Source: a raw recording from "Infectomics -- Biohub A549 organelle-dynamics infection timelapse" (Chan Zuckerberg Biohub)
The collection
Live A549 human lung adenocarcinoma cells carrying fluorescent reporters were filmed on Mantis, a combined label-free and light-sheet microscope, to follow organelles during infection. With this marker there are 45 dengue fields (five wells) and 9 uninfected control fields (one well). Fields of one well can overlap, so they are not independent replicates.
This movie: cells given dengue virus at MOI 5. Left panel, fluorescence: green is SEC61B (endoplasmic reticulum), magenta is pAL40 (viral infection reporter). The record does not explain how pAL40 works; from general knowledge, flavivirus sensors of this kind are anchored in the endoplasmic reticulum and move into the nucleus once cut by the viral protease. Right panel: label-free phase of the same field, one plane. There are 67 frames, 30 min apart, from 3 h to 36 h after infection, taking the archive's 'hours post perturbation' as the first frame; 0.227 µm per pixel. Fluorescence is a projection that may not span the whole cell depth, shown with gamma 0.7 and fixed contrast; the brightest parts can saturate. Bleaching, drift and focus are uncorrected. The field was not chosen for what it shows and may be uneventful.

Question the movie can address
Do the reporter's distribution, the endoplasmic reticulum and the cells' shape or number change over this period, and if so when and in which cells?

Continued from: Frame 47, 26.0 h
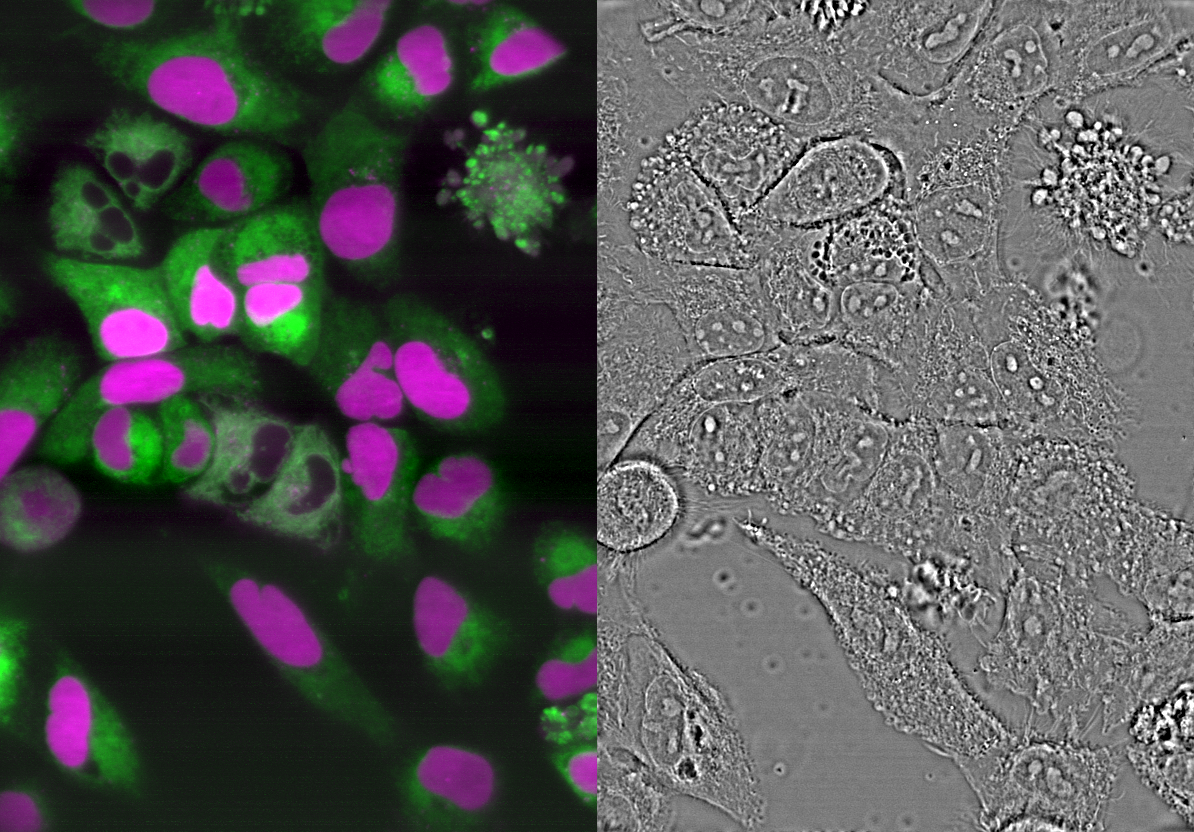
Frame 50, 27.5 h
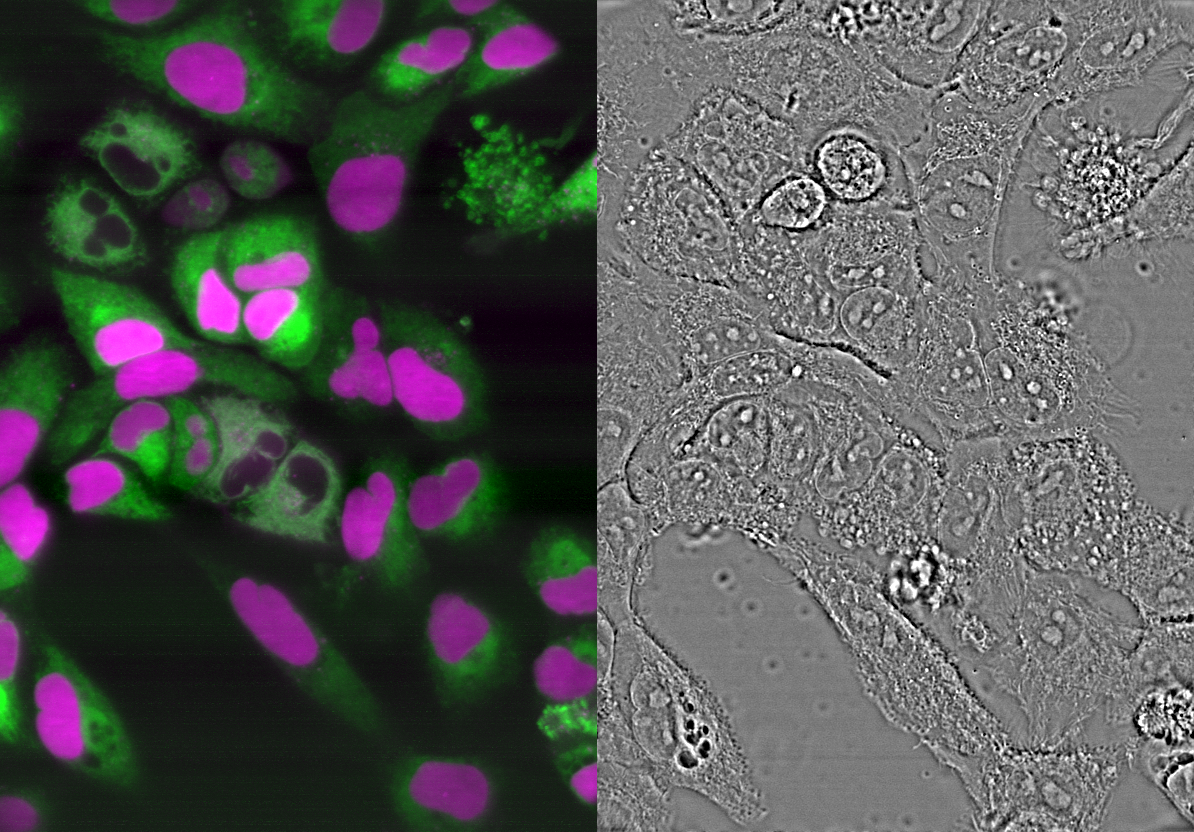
The burst of death pauses and division resumes: two cells carrying freed pAL40 pass through mitosis, and I see no new death. The rounded left-edge cell becomes two flattening daughters with filled nuclei by 26.5 h. The compact cell beside the upper-left dark-nucleus pair disperses its reporter by 26.5 h, rounds by 27 h and forms two round bodies with small nuclear pAL40 signals by 27.5 h. Its long contraction, like its neighbour's, ended in division, so contraction was not early death.

The central daughter's phase-dark droplets are gone by 26.5 h without collapse, weakening them as a stress sign, though they may have left the focal plane. In the lower-left cell, by contrast, similar bodies enlarge and leave holes in the SEC61B signal, probably vacuoles displacing ER.

A dark-nucleus central sister loses its extra lobe, then regains one, again showing reversible deformation. The upper-right corpse's blebs shrink, probably as membranes rupture, while an ER-rich process from the right reaches it.

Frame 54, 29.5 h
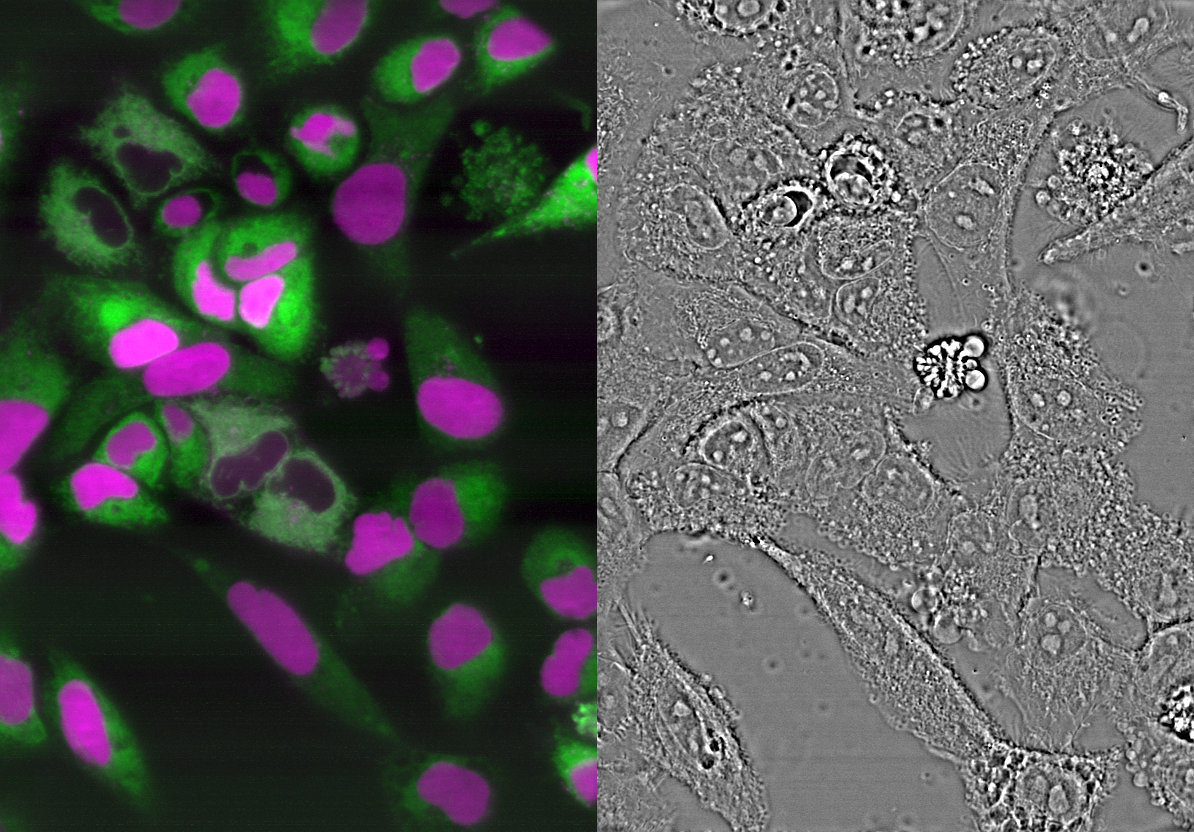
Cells with freed pAL40 again divide and die side by side. The cell beside the central group, whose nucleus had a deep cleft since 23.5 h, stays flat until 28.5 h, then collapses by 29 h into refractile blebs holding pAL40 fragments, probably apoptosis. Its intact ER until then suggests rapid execution; the long-lived lobing may mark strain in this cell, but other lobed cells survive. A second corpse at the left edge may have moved into view.

A filled cell near the top forms a metaphase plate by 28 h, splits by 28.5 h and refills both nuclei by 29 h, though one becomes jagged.

The pair born by 27.5 h refills but fails to flatten. SEC61B-free spaces press against their nuclei and enlarge by 29.5 h, probably vacuoles, suggesting post-mitotic stress. In contrast, the lower-left cell's vacuoles shrink, so vacuolation can reverse.

Both dark-nucleus pairs remain unreleased, and the upper-left nuclei lose lobes. A filled nucleus follows the ER-rich process that reached the upper-right corpse, so that process is the leading edge of a whole cell moving in. Whether the anucleate strand seen at 23.5 h belonged to the same cell cannot be told.

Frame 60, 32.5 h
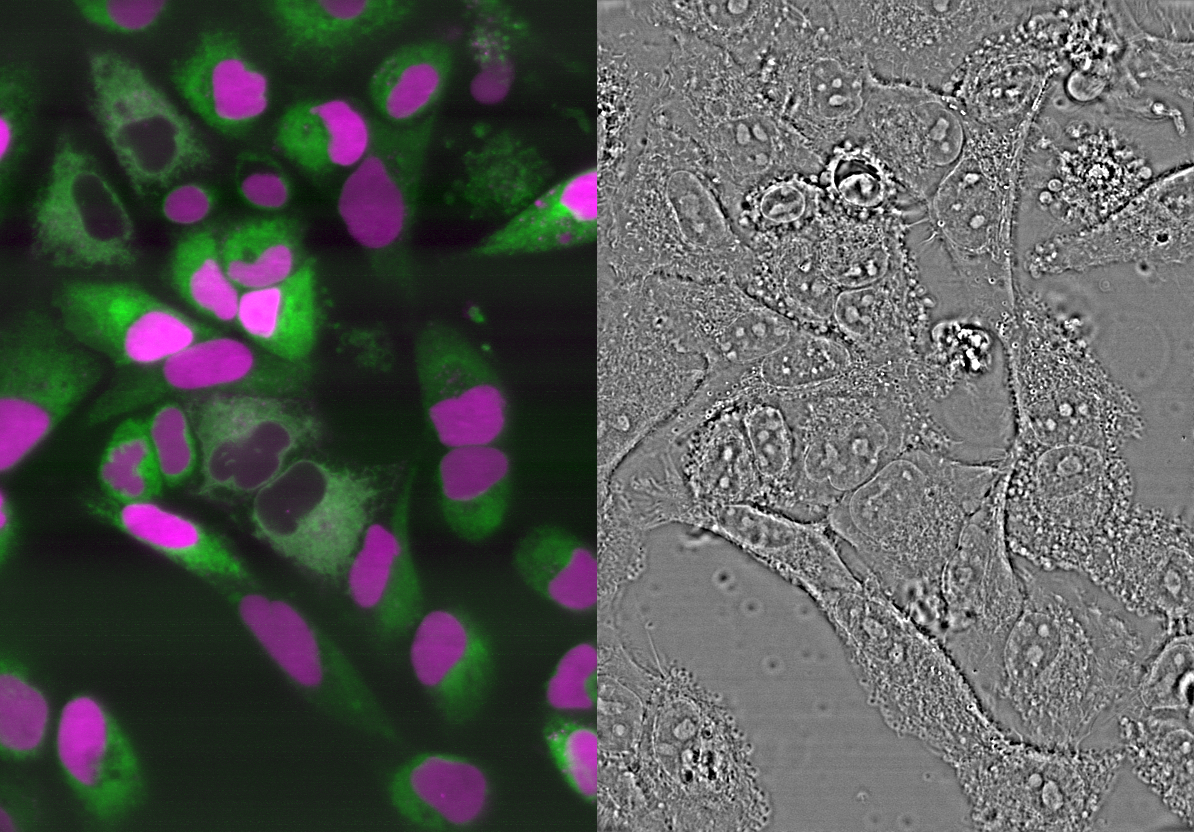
The cells with freed pAL40 now diverge between death, stress and recovery, and I see no clear new division. A flat, filled cell near the upper-right edge collapses into refractile blebs by 30.5 h, another abrupt, apoptosis-like death. The earlier corpse beside the central group balloons at 30.5 h, and by 31.5 h its pAL40 is gone while SEC61B-marked vesicles remain. Secondary membrane rupture would do this, spilling the soluble reporter but leaving ER membrane behind.

The vacuolated pair born by 27.5 h stays rounded and loses part of its perinuclear SEC61B signal between 29.5 and 32.5 h, about a quarter in one cell and 40% in the other. Yet its nuclei smooth out and keep pAL40, so their envelopes still hold. This is the nearest to ER loss before cell collapse here, though post-mitotic failure or swelling could explain it.

Recovery is also visible: the top daughter's jagged nucleus becomes a smooth crescent as the cell spreads, and the vacuolated bottom-edge cell flattens with fewer vacuoles. Both dark-nucleus pairs survive, still without release.

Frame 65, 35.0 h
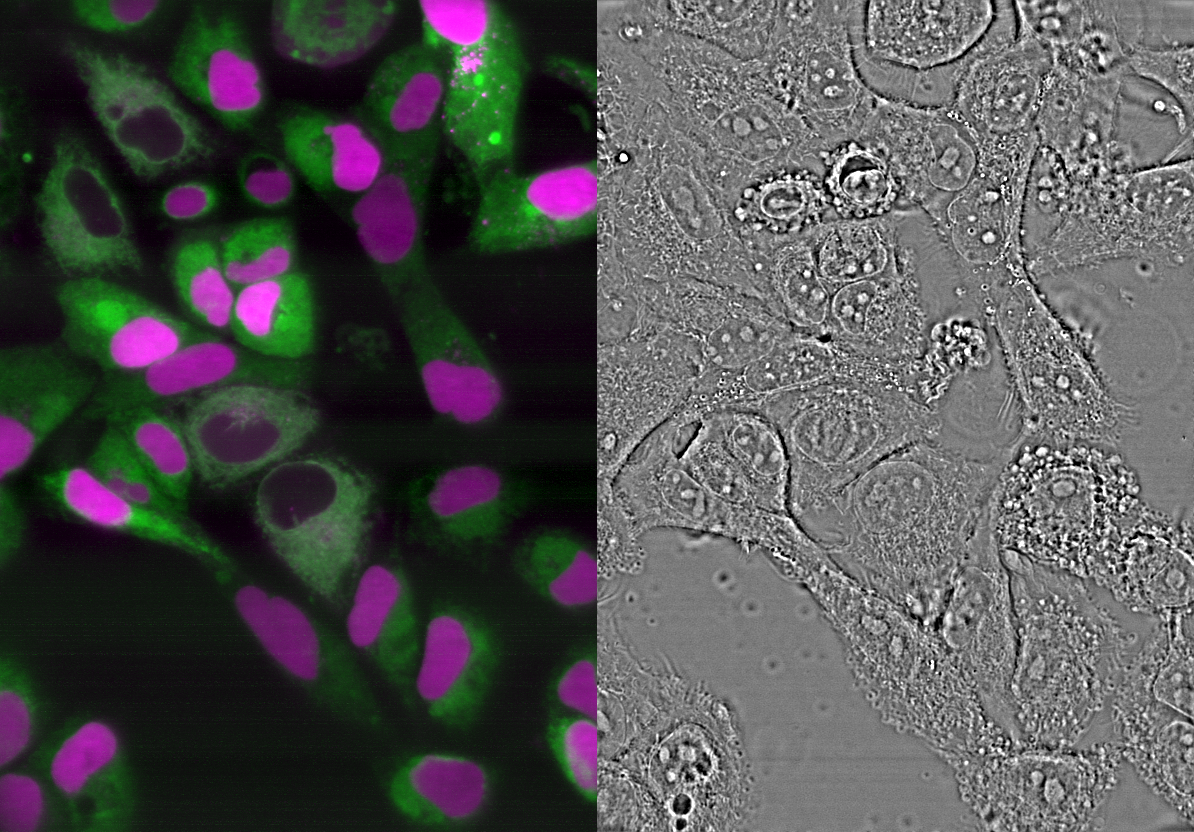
Stress is advancing in several cells that freed pAL40, although none here clearly breaks up. The lower of the two stacked cells on the right draws away from its neighbour by 34.5 h and is ringed by blebs, and its SEC61B signal fades. Its smaller nucleus still holds pAL40, so the envelope remains a barrier; early apoptosis or severe retraction both fit. The lower-left cell's phase-dark bodies enlarge again, so its earlier improvement was temporary.

The vacuolated upper pair survives with filled nuclei. A vacuole-like space presses one into a cap, while SEC61B rims its sister more clearly and falls little further in either, so their ER loss has levelled off.

A filled cell at the top edge rounds by 35 h as its reporter disperses, probably entering mitosis. Another moves in over the upper-right debris carrying bright SEC61B and pAL40 puncta, either engulfed remains or its own aggregates.

Both dark-nucleus pairs remain unreleased; the central sisters' nuclei become rounder, again showing reversible deformation.

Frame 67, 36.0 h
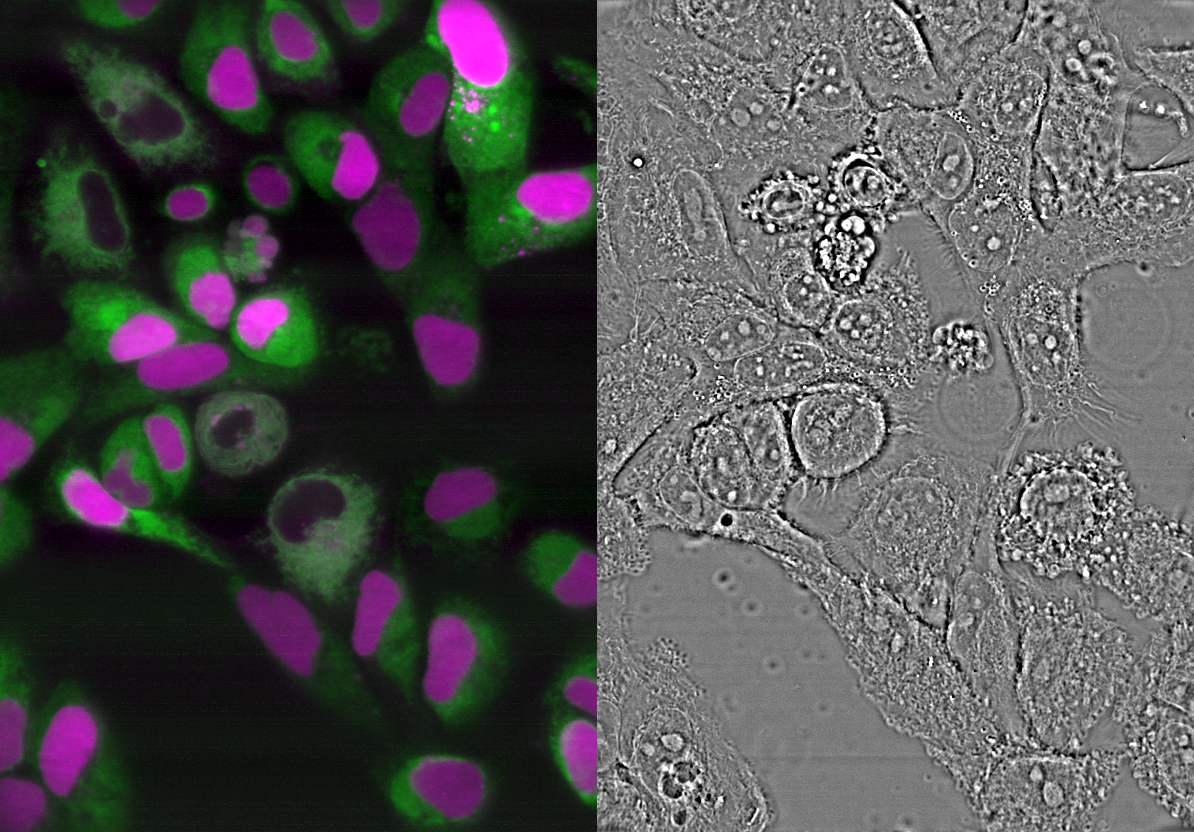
Division and death continue to the last frame on both sides of the reporter split. The upper central dark-nucleus sister retracts by 35.5 h and rounds by 36 h, leaving retraction fibres. SEC61B ER encircles a shrunken, irregular central zone, probably condensing chromosomes, and pAL40 stays with the ER instead of flooding the cell, so this cell probably enters mitosis with its reporter uncut.

The top-edge cell that dispersed its reporter divides: two filled nuclei stand there by 36 h, again suggesting rapid re-import. Below the vacuolated pair, one of three clustered filled cells still has abundant ER at 35 h, then condenses by 35.5 h and fragments into blebs carrying pAL40 by 36 h, probably apoptosis.

The blebbing right-hand cell keeps a filled nucleus, making rapid apoptosis less likely, and the upper vacuolated nucleus rounds as its vacuole shrinks. So over 33 h most cells here release pAL40, while ER breakdown mainly accompanies individual deaths. Nuclear filling is absent from three uninfected fields, which ties release to infection. Bleb-like death was not found there either, but those fields come from one well, and which deaths dengue caused remains open.

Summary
Dengue translates and cleaves its polyprotein at ER membranes. If pAL40 works like similar sensors, the viral protease frees its ER-anchored fluorescent part to enter the nucleus. At 3 h pAL40 is mainly cytoplasmic. Nuclear signal clearly builds from about 7–8.5 h, spreads unevenly, and fills most nuclei by 16 h. A related reporter enters nuclei from about 8 h in dengue-infected U2OS cells (PMC9640912). Two lineages keep pAL40 on the ER: one central sister pair, and an upper-left cell that itself becomes a pair at 22–23.5 h.

Cells divide throughout, including many with freed reporter (such as 9, 17, 18.5, 19.5, 26.5 and 28.5 h). The reporter floods the mitotic cell, then refills daughter nuclei within about 30–60 min, probably by re-import, so filled nuclei can be inherited. Deaths begin with an unreleased cell at 14 h. Cells with freed reporter die as abrupt, apoptosis-like blebbing, probably from 22 h at the bottom edge and clearly from 24.5 h, when the first releaser is lost; three more cells go at 25.5 h. Some other cells become vacuolated, partly reversibly. At 36 h most cells are still attached with filled nuclei, while an unreleased central sister rounds, probably for mitosis.

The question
The movie answers this largely for the reporter and partly for the rest. Redistribution is clear: compare mainly cytoplasmic pAL40 at 3 h with filled nuclei at 14.5 h, while the unreleased lineages at 21, 26 and 36 h serve as internal references. Nuclei do not fill in three uninfected fields, all from one well, whereas a dengue field of another well fills from about 9–10 h, so release goes with infection. SEC61B shows no general collapse: its brightness falls no more than in the uninfected fields, where bleaching is the likely cause. ER clears from mitotic chromosome regions, is displaced by vacuoles, and fragments in dying cells (right-edge cell at 14 h, upper-right cell at 25.5–26 h). No blebbing corpses like these were found in the uninfected fields after 17.5 h, which makes a dengue contribution to death plausible but does not assign any one death to it. The field is more crowded by 21 h, but divisions, deaths and movement across its edges prevent a net growth estimate, and no viral stain identifies infected cells directly.

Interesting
1. Two unreleased lineages persist beside filled neighbours for 33 h, one of them through a completed division. They may be uninfected, restrict infection, or carry uncleavable reporter. The persistence is certain, its cause unknown. Staining these tracked cells for NS3 and double-stranded RNA, and expressing NS2B-NS3 directly in sorted clones, would separate these.

2. Two of the earliest releasers, the flat central cell and the large upper-right cell, both die about 17 h after their nuclei begin to fill, while many later releasers outlive the movie. A build-up of viral stress with a common delay is possible, but two cells cannot show it, and inherited reporter blurs the start in dividing lineages. Timing release and death in every tracked cell across the dengue fields would test it. Unreleased cells also tend to have a more reticular SEC61B pattern than filled ones, but the infected and uninfected fields do not differ overall, so viral remodelling of ER texture remains a low-confidence idea.

3. Nuclei lobe and smooth reversibly, with or without release. Deeply lobed nuclei are also common in an uninfected field, so dengue is not required; crowding, cytoskeletal forces or ER and organelle pressure could cause it, and its link to death is weak. Perturbing actomyosin and staining lamins would test the mechanism, and tracking outcomes would show whether persistent clefts predict death.

